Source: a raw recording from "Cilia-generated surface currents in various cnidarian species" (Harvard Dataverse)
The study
The authors filmed live cnidarians of many groups (including corals, anemones, octocorals, hydrozoans and jellyfish) after applying a concentrated suspension of fluorescent beads, to trace any water movement along the body surface. There are usually three specimens or colonies per species; no treatments or controls are recorded.

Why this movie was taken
It is one recording of that species survey, showing colony #2 of Pseudopterogorgia sp., a gorgonian octocoral (branches bearing retractile eight-tentacled polyps). Beads are 63-75 µm; when they were applied is not recorded. It is a magnified colour video under red fluorescence lighting. Beads are bright dots, clumps or clouds, or discs when out of focus, and glow enlarges them. No tissue stain is recorded and cilia are not labelled. Orientation and µm per pixel are unknown; the round black border is the edge of the optics. The excerpt, chosen for a steady view, has 300 frames, 0.1668 s apart (one in 5 kept), from 78.0 to 127.9 s of a 164 s video. Beads can also move by sinking, leftover flow or the animal's own movements, and can stick in mucus; whole-view shifts and focus or brightness changes can come from the camera or operator.

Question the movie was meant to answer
Is there any water movement along the colony's surface, as traced by the beads, and if so, where and in what direction?

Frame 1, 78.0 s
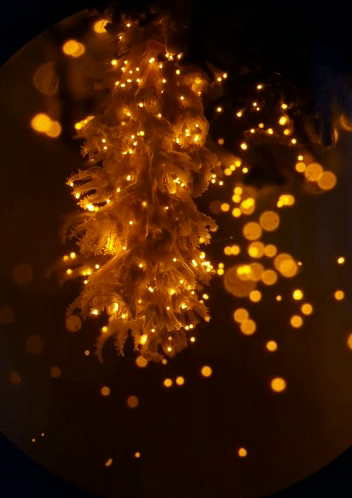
This is a gorgonian branch, a colony of polyps joined by a shared living tissue (coenenchyme) over a flexible axis and linked inside by gastrovascular canals. Each polyp carries eight tentacles fringed with pinnules, which widen the surface for catching particles and exchanging gas, and muscles can withdraw it into the branch. Octocorals are generally thought to rely heavily on ambient currents to bring food and oxygen, and they also have ciliated epithelia, notably in the pharynx, that move water into the gut cavity. Whether cilia on the outer surface also drive a current here is what the beads test: such a current should carry beads along tissue in a consistent direction, unlike sinking or leftover flow, which would also move beads far from the colony.

The colony is now in a feeding-type posture, with polyps expanded along the branch and around its tip, and their pinnule fringes spread into the water. That suggests the beads have not provoked general withdrawal. Many beads lie against tentacles and between polyps, probably caught on pinnules or in mucus, though some may only overlap the tissue in this view. Others lie in open water beside the branch, many out of the focal plane. A single frame cannot yet show whether any are moving.

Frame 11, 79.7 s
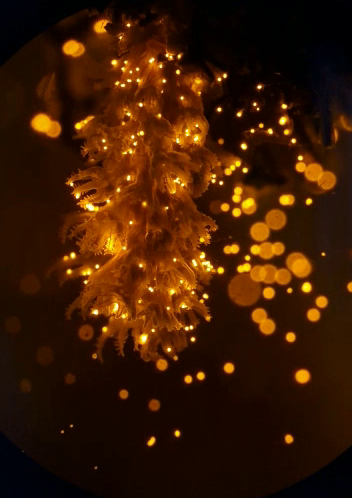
The water around the branch is moving, but the pattern looks like a bulk flow passing the colony, not a current the colony drives. Free beads travel toward the tip on one flank, cross beneath it, then move outward and slightly back toward the base on the other flank, so sinking alone cannot explain the path. Travel is fastest well beyond the tip and slower close to the tentacles, where two small beads slip past the tip. A surface driven by cilia would usually give its strongest flow near the tissue, whereas passing water is slowed by drag near a branched body, though unequal bead depths blur this comparison. The source is probably leftover circulation from adding beads or other flow in the dish.

The polyps stay expanded with no visible tentacle flick or withdrawal. Beads against them hold position, which suggests capture on pinnules or in mucus. Several beads just off the sheltered flank also barely move, in slack water or stuck to something unseen. Weak ciliary flow within the fringe is not excluded.

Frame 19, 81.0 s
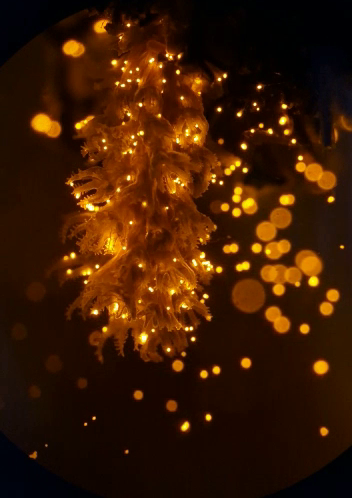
The colony is still being washed by passing water and shows no sign of driving its own current. Bulk flow across the tip continues steadily: the bead hugging the outermost tentacles moves least, beads a little further out about twice as far, and the most distant about four times as far. That gradient fits drag from the expanded polyps, although bead depth may also contribute.

The flow is layered. Off the downstream flank, one strongly defocused bead drifts outward and slightly tipward while neighbours move outward and slightly baseward, probably at another depth. Further up, a free bead moves rapidly away through a cluster that stays put, so those beads may be stuck to mucus or an unseen surface, though slack water at another depth remains possible.

Beads on the tentacles show no transport toward mouths or along the branch, consistent with adhesion. Most polyps stay spread, but right at the end one mid-branch polyp on the downstream flank begins to fold its pinnule fringe, a muscular movement. Fine ciliary flow between pinnules could still escape beads this large.

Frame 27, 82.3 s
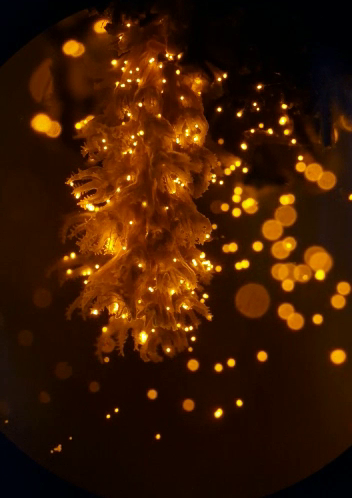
One polyp has just flexed, while the colony as a whole still sits in a passing flow it does not appear to drive. Between about 80.8 and 81.2 s a mid-branch polyp on the downstream flank folded its pinnule fringe inward, bringing beads stuck to it to the edge of the crown, and it stays folded. This is muscle, not cilia, and its neighbours did not visibly follow; a feeding-type flexion and a response to contact are both possible, and no bead is seen entering a mouth.

Beads keep crossing beneath the tip in the same direction, slowest beside the outermost tentacles. Depth now looks important too: at similar distances beyond the tip, a blurred bead travels only about half as far as its sharply focused neighbours. My earlier drag explanation for the gradient is therefore incomplete, since the water is also moving in layers.

On the downstream flank, outer beads near the tip move outward, while those close to the polyps or nearer the base barely shift. This fits slack water in the branch's lee, although the still beads could be stuck. A blurred oval appears beside the basal part of the branch, but it is too indistinct to call polyp movement.

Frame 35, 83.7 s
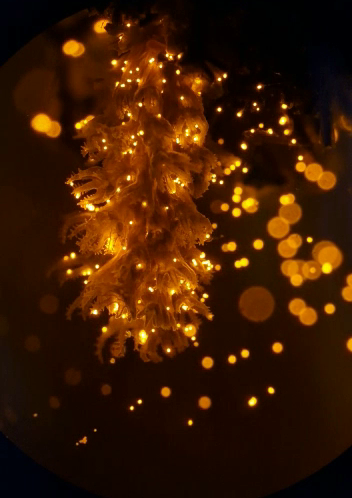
The colony remains a passive, expanded obstacle in the passing water. Faint upstream beads move tipward and in toward the branch, then the flow crosses the tip and turns outward and baseward, as before. Beads just outside the tip tentacles move least, several blurred ones beyond them two to three times as far, and the sharply focused outer beads about six times as far. On the downstream flank, movement falls toward the branch and toward its base, and one small bead outruns its defocused neighbours, again showing layered flow.

Some water may also pass behind or in front of the tip polyps. A dim disc shifts downstream across their tentacles, and a brighter one appears abruptly at the tip's downstream edge, perhaps emerging from behind a tentacle; capture cannot be inferred. The oval beside the basal part has broadened and faded, which makes polyp movement less likely and a very defocused bead or changing light more plausible. Beads on the polyps show no consistent transport along the surface, and no polyp visibly withdraws.

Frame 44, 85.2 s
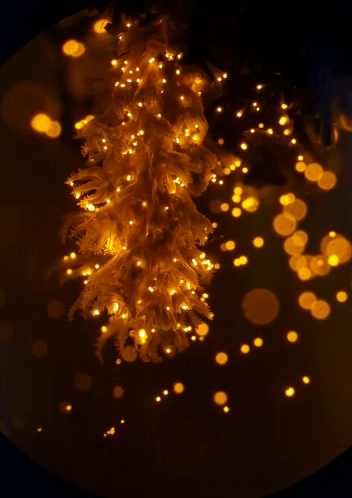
The colony still acts as a passive, expanded obstacle, and water passes behind its tip tentacles as well as around them. The disc that appeared at the tip's downstream edge has moved away from the polyps at about the speed of beads just beyond it, and part of a tentacle stands out dark against its edge as it leaves, so it was probably behind that tentacle. The dim disc has kept crossing the tip tentacles at roughly half that speed. Neither was captured at the surface.

The sharp outer beads move nearly three times as far as the departing disc and about six times as far as the dim one. On the downstream flank, movement again fades toward the branch and its base. A few free-looking beads there creep slightly baseward, one hint of a slow eddy in the colony's lee, but the shift is too small to assign to cilia.

Beads on the tentacles show no shared transport along the branch or toward mouths, consistent with adhesion, and no polyp withdraws. The faint oval beside the basal part has drifted tipward and outward, which favours a very defocused bead over polyp movement.

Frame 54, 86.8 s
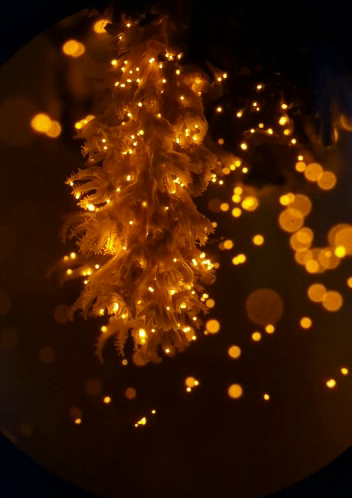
Three neighbouring polyps near the tip flex within about 1.3 s, the clearest animal movement so far. First, at about 85.6 s, a tentacle on the upstream side near the tip pulls a stuck bead inward. From then until about 86.5 s a downstream polyp bends a tentacle that had a bead at its end, and the bead swings in to little more than half its former distance from the polyp's centre. At about 86.6 s the next polyp toward the base curls several tentacles into hooks. The beads travel with the tentacles, so muscle carries them, not surface cilia. This looks like feeding-type flexion, or a response to contact; no bead is seen entering a mouth, and there is no general withdrawal.

The water around them keeps its own pattern. Just beyond the tip, two sharply focused beads overtake a blurred disc on nearly the same line, covering about two and a half times its distance, so depth alone can set this speed difference. The earlier disc keeps leaving the tip's downstream edge, and another small one now emerges there.

In the lee, a bead pair creeps slightly baseward and toward the branch. This modestly supports a slow eddy, though weak ciliary influence remains possible.

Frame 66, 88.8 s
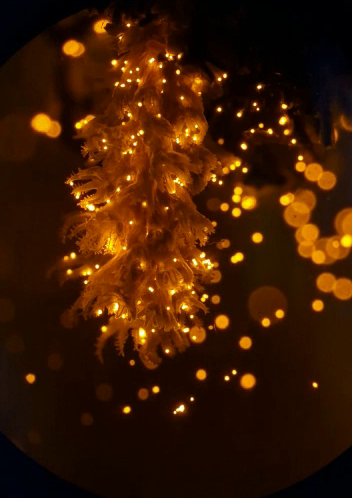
The polyps that flexed are holding or slowly unbending, in a steady flow the colony does not appear to drive. The hooked tentacles of the downstream polyp stay curled and the neighbouring tentacle keeps its bead close in, while the bead on the upstream tip polyp drifts back outward as its tentacle relaxes. Fast flexion followed by slow extension is muscle at work, and the beads remain attached instead of being swallowed.

Beads cross beneath the tip without surges and turn baseward downstream, while another sharp bead arrives from the upstream side at a similar speed. Just past the tip, sharp beads cover about three to four times the distance of blurred discs, and one overtakes a disc on nearly the same line, again indicating layered water.

One disc slides past the outermost tip tentacles with their pinnules standing out dark against it, so it passes behind them; another emerges among those on the downstream edge and drifts outward. Neither behaves like captured prey. In the lee, a few beads creep baseward and slightly toward the branch while those nearer the tip move outward. That strengthens the case for a slow wake eddy, though weak ciliary pull remains possible.

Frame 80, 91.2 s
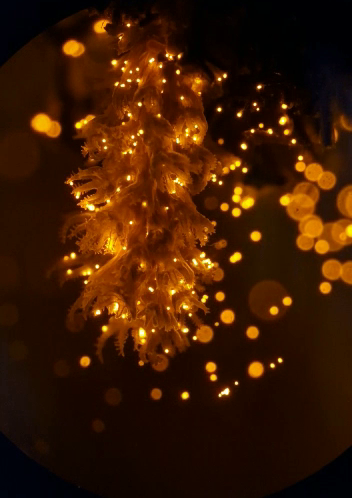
The colony stays passively expanded while the same layered flow carries water past it, with no sign that its surface drives that flow. Sharp beads just beyond the tip move about four to five times as far as blurred discs nearby, and a small pair overtakes a disc directly in its path, covering over three times its distance. Both turn baseward at a similar angle, so the layers share a direction but not a speed.

At the tip's downstream edge, one bead on the tentacles barely moves while the disc it had overlapped slides outward. This separates a probably adhered bead from free water passing at another depth. Another disc continues across the outermost tip tentacles without being held.

In the lee, several beads still creep slightly baseward and toward the branch, about twenty times less than the fast outer beads. A slow wake eddy remains likelier than ciliary pull, which is not excluded. No polyp visibly flicks or withdraws, and beads on the polyps show no shared transport.

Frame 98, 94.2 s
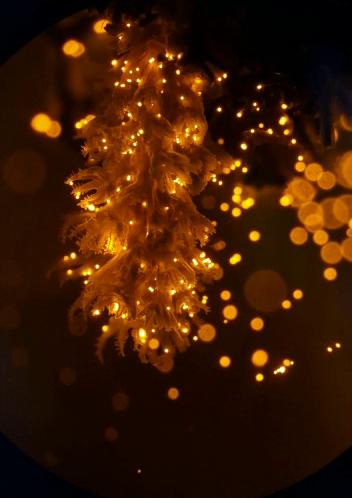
The colony stays passively expanded in flow it does not appear to drive. One bead gives a direct test of drag: it starts upstream, passes over the tip tentacles, probably in front of them, and keeps almost the same speed as the sharp beads further out, without pausing or being caught. A small newcomer much farther beyond the tip is no faster. My earlier idea that speed falls toward the tentacles therefore overstated drag; the water layer a bead sits in seems to matter more. Another sharp bead passes a blurred disc on nearly the same line, covering about six times its distance.

Well off the downstream flank, defocused discs drift baseward and a few also edge toward the branch, while beads on the upstream side move tipward. That resembles slow circulation around the colony, probably in the dish or its wake, though weak ciliary pull is not excluded. Beads on the polyps hold position, and no polyp visibly withdraws or makes a feeding stroke.

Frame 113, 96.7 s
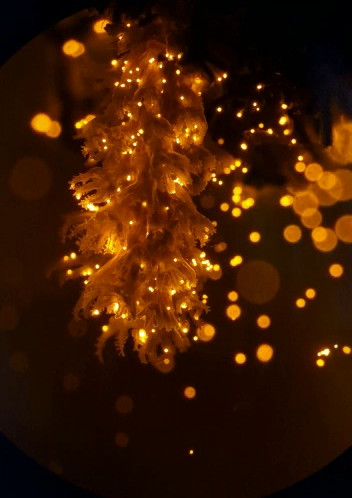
A mid-branch polyp on the upstream flank flexes at about 95.2 s: within a few tenths of a second its outstretched tentacles draw inward together, carrying the beads stuck to them, and they stay shortened. Neighbouring polyps do not follow at that moment, although a tentacle nearer the tip on the same flank slowly alters its bend. The quick, local pull is muscular, perhaps a feeding-type flexion; no transfer to a mouth is visible and the polyp does not withdraw.

The colony otherwise remains an expanded obstacle in flow it does not appear to drive. The same bead that passed over the tip polyps crosses them completely without being held, still about as fast as sharp beads far beyond the tip, so depth layer continues to set speed more than distance from tissue. It ends over a blurred disc at the downstream edge that barely moves, so the two probably lie at different depths.

In the lee, direction also changes with depth: a very blurred disc drifts baseward and toward the branch while sharper beads nearby move outward. Beads closer to the tissue are not drawn in, which favours a return flow or wake eddy over ciliary pull.

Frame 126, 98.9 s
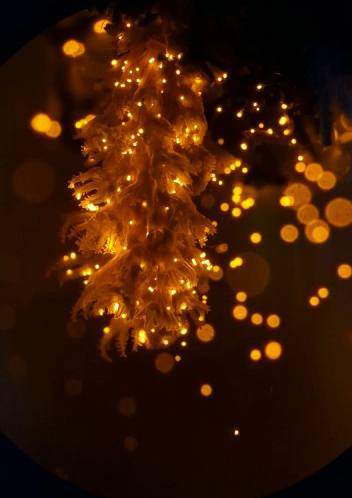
The colony now makes its strongest movement so far: polyps clustered at the branch tip contract almost together while the rest stay expanded. Between about 98.2 and 98.7 s a tentacle on the upstream side near the tip pulls its stuck bead inward, the same tentacle that flexed at 85.6 s, and one to two tenths of a second later the outermost tip tentacles fold toward the branch. A bead at the downstream edge, still until then, moves inward with them, and so does one on the tip itself. These beads are carried by muscle, not by surface cilia. The close timing suggests a signal, or a shared stimulus, reaching adjacent polyps, but no other part of the branch visibly follows. This could be a feeding flexion or a local reaction to contact. No bead is seen entering a mouth.

A blurred disc that had overlapped these tentacles stays put and is now exposed, so it lay at another depth.

The passing flow does not visibly change with the contraction. The bead that crossed the tip separates from its almost stationary disc and travels about as far as a sharp bead well beyond the tip, again supporting depth layering over drag. Blurred discs in the lee keep drifting baseward and toward the branch, consistent with return flow.

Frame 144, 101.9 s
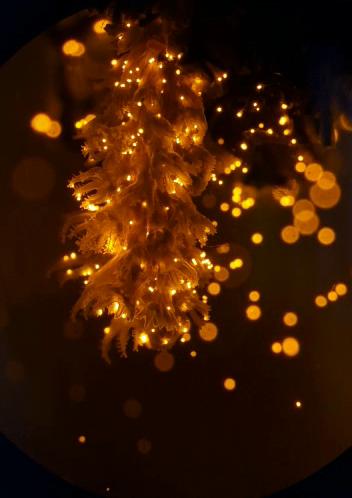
The colony remains expanded in a flow it does not appear to drive, and the folded tip tentacles show no clear re-extension, so that contraction lasts at least a few seconds without spreading. No bead is seen being transferred to a mouth.

Depth layering gets its neatest test yet: off the downstream flank near the tip, one bead passes straight over another and travels roughly four times as far. Closer in, a very blurred disc drifts toward the branch and slightly baseward, while another emerges from among the tentacles and moves outward. Such opposite motions side by side fit a three-dimensional wake or return flow better than a steady ciliary pull across this flank.

Farther off that flank, a disc drifting baseward lights up a fringed edge beside the dark area with motionless beads. This is probably pinnules on an unlit neighbouring branch. If so, many of those beads may be stuck to tissue, so my reading of them as slack water was too ready.

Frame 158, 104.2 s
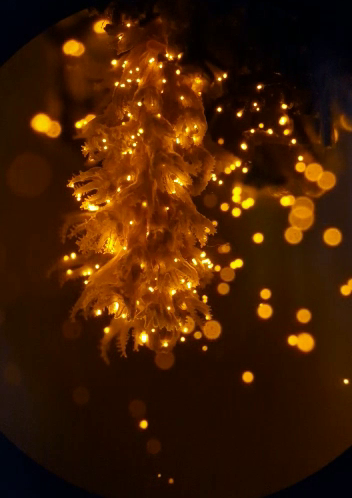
The colony keeps its posture, with polyps expanded and the tip tentacles still folded, in water whose motion does not follow its surface. A sharp bead passes between two blurred discs beyond the tip, covering about six times one disc's distance and over ten times the other's. The fast layer is therefore still running, with two more small beads following it in.

Nearer the tissue, flow still has no single direction. On the downstream flank, two discs beside the polyps drift outward while the very blurred one overlapping them moves toward the branch and fades. Another disc emerges among the tip tentacles. On the upstream flank, very blurred discs now edge away from the branch, against the sharp beads' path; so my picture of upstream water simply moving tipward was too simple. These opposing layers suggest three-dimensional circulation, probably in the dish.

The probable neighbouring branch's fringed edge dims as one disc moves off, consistent with passing backlight. Attached beads show no transport toward mouths, though finer ciliary flow remains untested.

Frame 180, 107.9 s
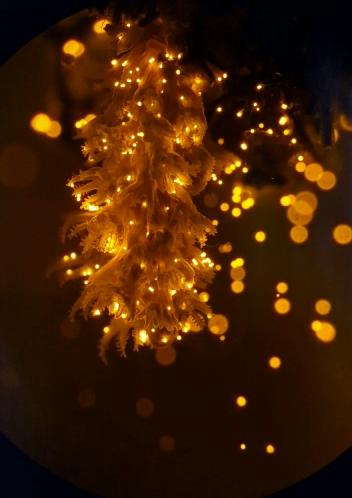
Individual polyps keep flexing while the colony stays expanded in a steady flow it does not appear to drive. At about 104.5 s a mid-branch polyp on the upstream flank abruptly rearranges its pinnule fringe. At about 107.6 s the downstream polyp that hooked its tentacles at 86.6 s, and had since uncurled, hooks them again. Each event takes a few tenths of a second and stays within one crown, so these are separate muscular acts, perhaps triggered by beads on the pinnules.

Three small beads beyond the tip move side by side at constant speed, angling baseward, while blurred discs nearby cover only about a seventh to a fourteenth of their distance. With no surge accompanying the flexions, nothing in this layer suggests pumping by polyps or tentacles. Beside the downstream tip tentacles, a small bead drifts outward across a larger disc at about three times its speed and is not caught. On the upstream flank, the very blurred disc keeps moving away from the branch and baseward, supporting circulation with opposing layers.

The tip tentacles remain folded, and one bead at their downstream edge shifts slightly inward early on, then largely holds; no transfer to a mouth is visible. Attached beads show no shared transport along the branch, so a surface current remains unsupported.

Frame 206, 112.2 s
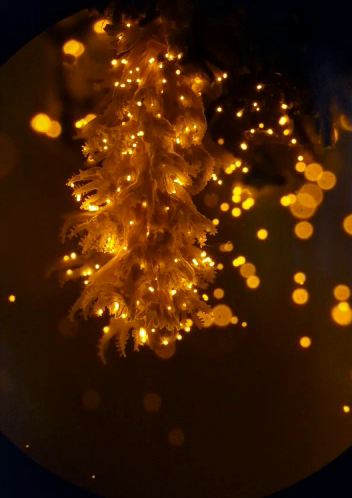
The folded tip polyps have begun to re-extend: a bead stuck to them has crept back about a quarter of the way to its place before the contraction. A fold made in half a second is thus being undone over tens of seconds, as expected when tentacles relax and slowly refill and lengthen. On the upstream side near the tip, the tentacle that flexed earlier makes another small inward shift at about 109.5 s.

The colony otherwise stays expanded in water it does not appear to drive, and the fast layer beyond the tip keeps running without surges. The smallest leading bead angles outward and baseward at constant speed, covering roughly ten to twenty times the distance of blurred discs there. Two more small beads follow from upstream.

One disc sliding outward at the tip's downstream edge silhouettes a tentacle's pinnules, so it too passes behind the polyps. Higher on that flank, another disc pulls away from a bead that holds its place, probably one stuck to a tentacle. A disc just off the tip creeps baseward, partly overlapping the polyps, which could be return flow or weak ciliary pull. Attached beads show no shared transport along the branch, leaving a surface current unsupported.

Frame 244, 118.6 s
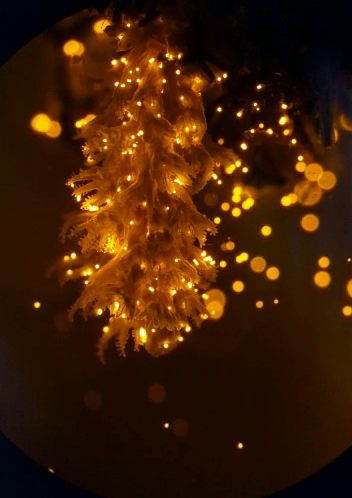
The tip polyps continue their slow recovery while others make brief flexions. The bead on the folded tip has now regained about half the distance it lost, so relaxation is clearly under way. At about 113 s the upstream tentacle near the tip pulls in again, and at about 118.4 s a long pinnate tentacle on the downstream polyp, spread across the discs behind it, snaps inward within a frame or two. A small drifting bead lay close beside that tentacle, so contact is a possible trigger, but the bead is not seen going to a mouth.

The layered water carries on unaltered. Beyond the tip, two sharp beads at different distances from the tissue travel almost equally far without surging, while blurred discs there cover about a fourteenth or less of that distance. Another bead arrives upstream, so the fast layer is still supplied.

Beside the downstream tip tentacles, two discs come to overlap while moving differently: one emerges from among the tentacles and goes outward and baseward, while the larger one creeps baseward and toward the branch. Another disc at the tip also creeps baseward and slightly upstream. Opposite motion at different depths fits wake or return flow better than one steady pull along the surface. Attached beads mid-branch show no shared transport.

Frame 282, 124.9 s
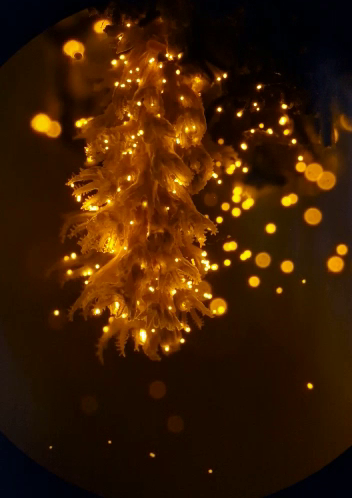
The tip polyps have nearly unfolded, their marker bead having regained about four-fifths of its lost ground, and a tip tentacle now stands free at the end of the branch. The downstream tentacle that snapped in at 118.4 s is also spread again within a few seconds. Other polyps flex meanwhile: at about 119.6 s one a little baseward folds, and its bead cluster then shifts tipward with the tentacle for about two to three seconds; at about 120.4 s a polyp on the upstream flank, and at about 122.6 s one on the downstream side nearer the base, rearrange their tentacles abruptly. These are local muscular acts at different times.

The water does not respond to them, and its layers now visibly oppose each other beyond the tip. A sharp bead crosses outward and baseward at constant speed, while two of the three blurred discs there creep back toward the upstream side, over about a thirtieth to a twentieth of its distance. Several more beads enter from upstream.

Beside the downstream tip tentacles, the two overlapping discs separate: the larger moves baseward and inward, dimming as it passes behind the tentacles, while the other moves outward with a small bead sliding across it uncaught. Circulation in depth explains this better than surface cilia. I see no transfer to mouths.

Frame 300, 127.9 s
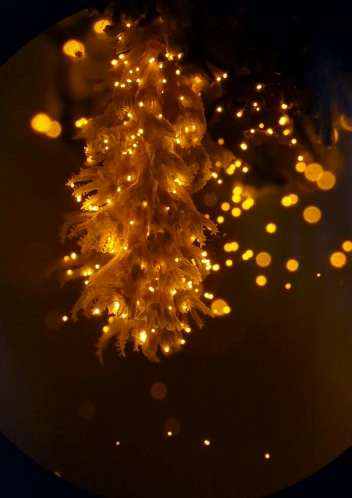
The colony ends this excerpt expanded, with the tip polyps' fold largely undone. The bead on the tip tentacles has regained about nine-tenths of the ground it lost at 98.5 s, although one at the downstream edge has recovered little, so re-extension is uneven. At about 126 s polyps near the base of the view shift their pinnule fringes within a few tenths of a second, another small muscular flexion without visible prey transfer.

The layered flow continues independently. Four small beads beyond the tip cross outward and baseward side by side at near-equal, steady speed, while two blurred discs there creep the other way over a tenth or less of that distance. Beside the downstream tip tentacles, the inward-moving disc fades from sight, probably behind them, while a small bead slips outward past another, almost stationary disc, uncaught. Farther off that flank, beads leave at very different speeds past others that hold still. On the upstream flank, a bead drifts tipward toward the branch, but sharing the direction of the passing flow, it need not be drawn by cilia.

Overall, these beads reveal ambient or leftover circulation plus repeated, local muscular flexion of polyps, but no consistent surface current; finer ciliary flow remains untested.

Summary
This gorgonian branch bears polyps joined by shared tissue, each with muscular, pinnule-fringed tentacles. From 78.0 to 127.9 s most polyps stayed expanded, while layered water carried free beads tipward on one flank, past the tip, then outward and often baseward on the other. A bead tracked across the tip polyps at nearly the speed of beads far beyond them (91.2-98.9 s) showed that depth layer mattered more than drag. By 124.9 s neighbouring layers beyond the tip moved in opposite directions. Beads on tentacles stayed attached, and any rapid movement came from the tentacles carrying them. Polyps flexed repeatedly and mostly one at a time: about 81.0 s, three near the tip at 85.5-86.8 s, then 95.2, 104.5, 107.6, 113.0, 118.4, 119.6, 120.4, 122.6 and 126 s, with a joint contraction of the tip polyps at 98.2-98.7 s. Flexion took tenths of a second to about a second. Recovery after the tip contraction took tens of seconds: the bead on the tip had regained about half its ground by 118.6 s and nine-tenths by 127.9 s. I saw no bead enter a mouth.

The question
The movie answers this partly. Water moves close to the colony: tipward upstream, across the tip, then outward and often baseward downstream (79.7-127.9 s). However, it does not follow the tissue, fast flow also lies far from it, and it does not visibly change when polyps flex. In the other two colonies filmed, most tracked beads also crossed the view in the same direction relative to the camera, although the branches lean differently; that suggests circulation in the set-up, but camera orientation is unknown. Attached beads show no shared transport along the branch. I therefore find no evidence for a colony-driven current. Weak ciliary flow remains possible. In a stony coral, cilia make vortices only 0.2-0.5 mm across, near the tissue (PMC7200650); such local, reversing flow could escape 63-75 µm beads under this background, so opposite bead motions alone do not exclude cilia.

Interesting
1. Flexions are fast, local and repeated: one tentacle near the tip pulled in at 85.6, 98.3 and 113.0 s, and one polyp hooked its tentacles at 86.6 and again at 107.6 s. Only neighbours near the tip clearly acted together (85.5-86.8 and 98.2-98.7 s). In colony #1, by contrast, several polyps folded within about a second, so responses can involve many polyps, and stimulus strength may decide how far they spread. I am confident of the flexions, not their cause. Touching single polyps with clean or food-coated beads while filming neighbours would test this.

2. Tentacles carried beads inward but did not visibly deliver them to mouths. After 86 s one bead was held close to its polyp, then probably the same bead swung back out by about 106 s as the tentacle extended. The polyps may respond to contact yet reject or ignore inert particles. Retention is fairly certain; its explanation is not. Longer filming with matched inert and prey-extract-coated beads, plus mucus staining, would help. A faint thread from one downstream polyp's fringe toward a small particle, visible through much of the excerpt, hints that mucus can also tether material off the tissue.

3. Water passes behind the crown: pinnules stood out dark against discs sliding past the tip (87.5-90 s) and its downstream edge (106-114 s). Whether it also passes between tentacles is unclear. Flow models of gorgonian polyps predict little flow between or over polyps in slow water and recirculation downstream in faster water (PMC10038146). Three-dimensional tracking of smaller beads, with polyps expanded versus retracted, would test it.

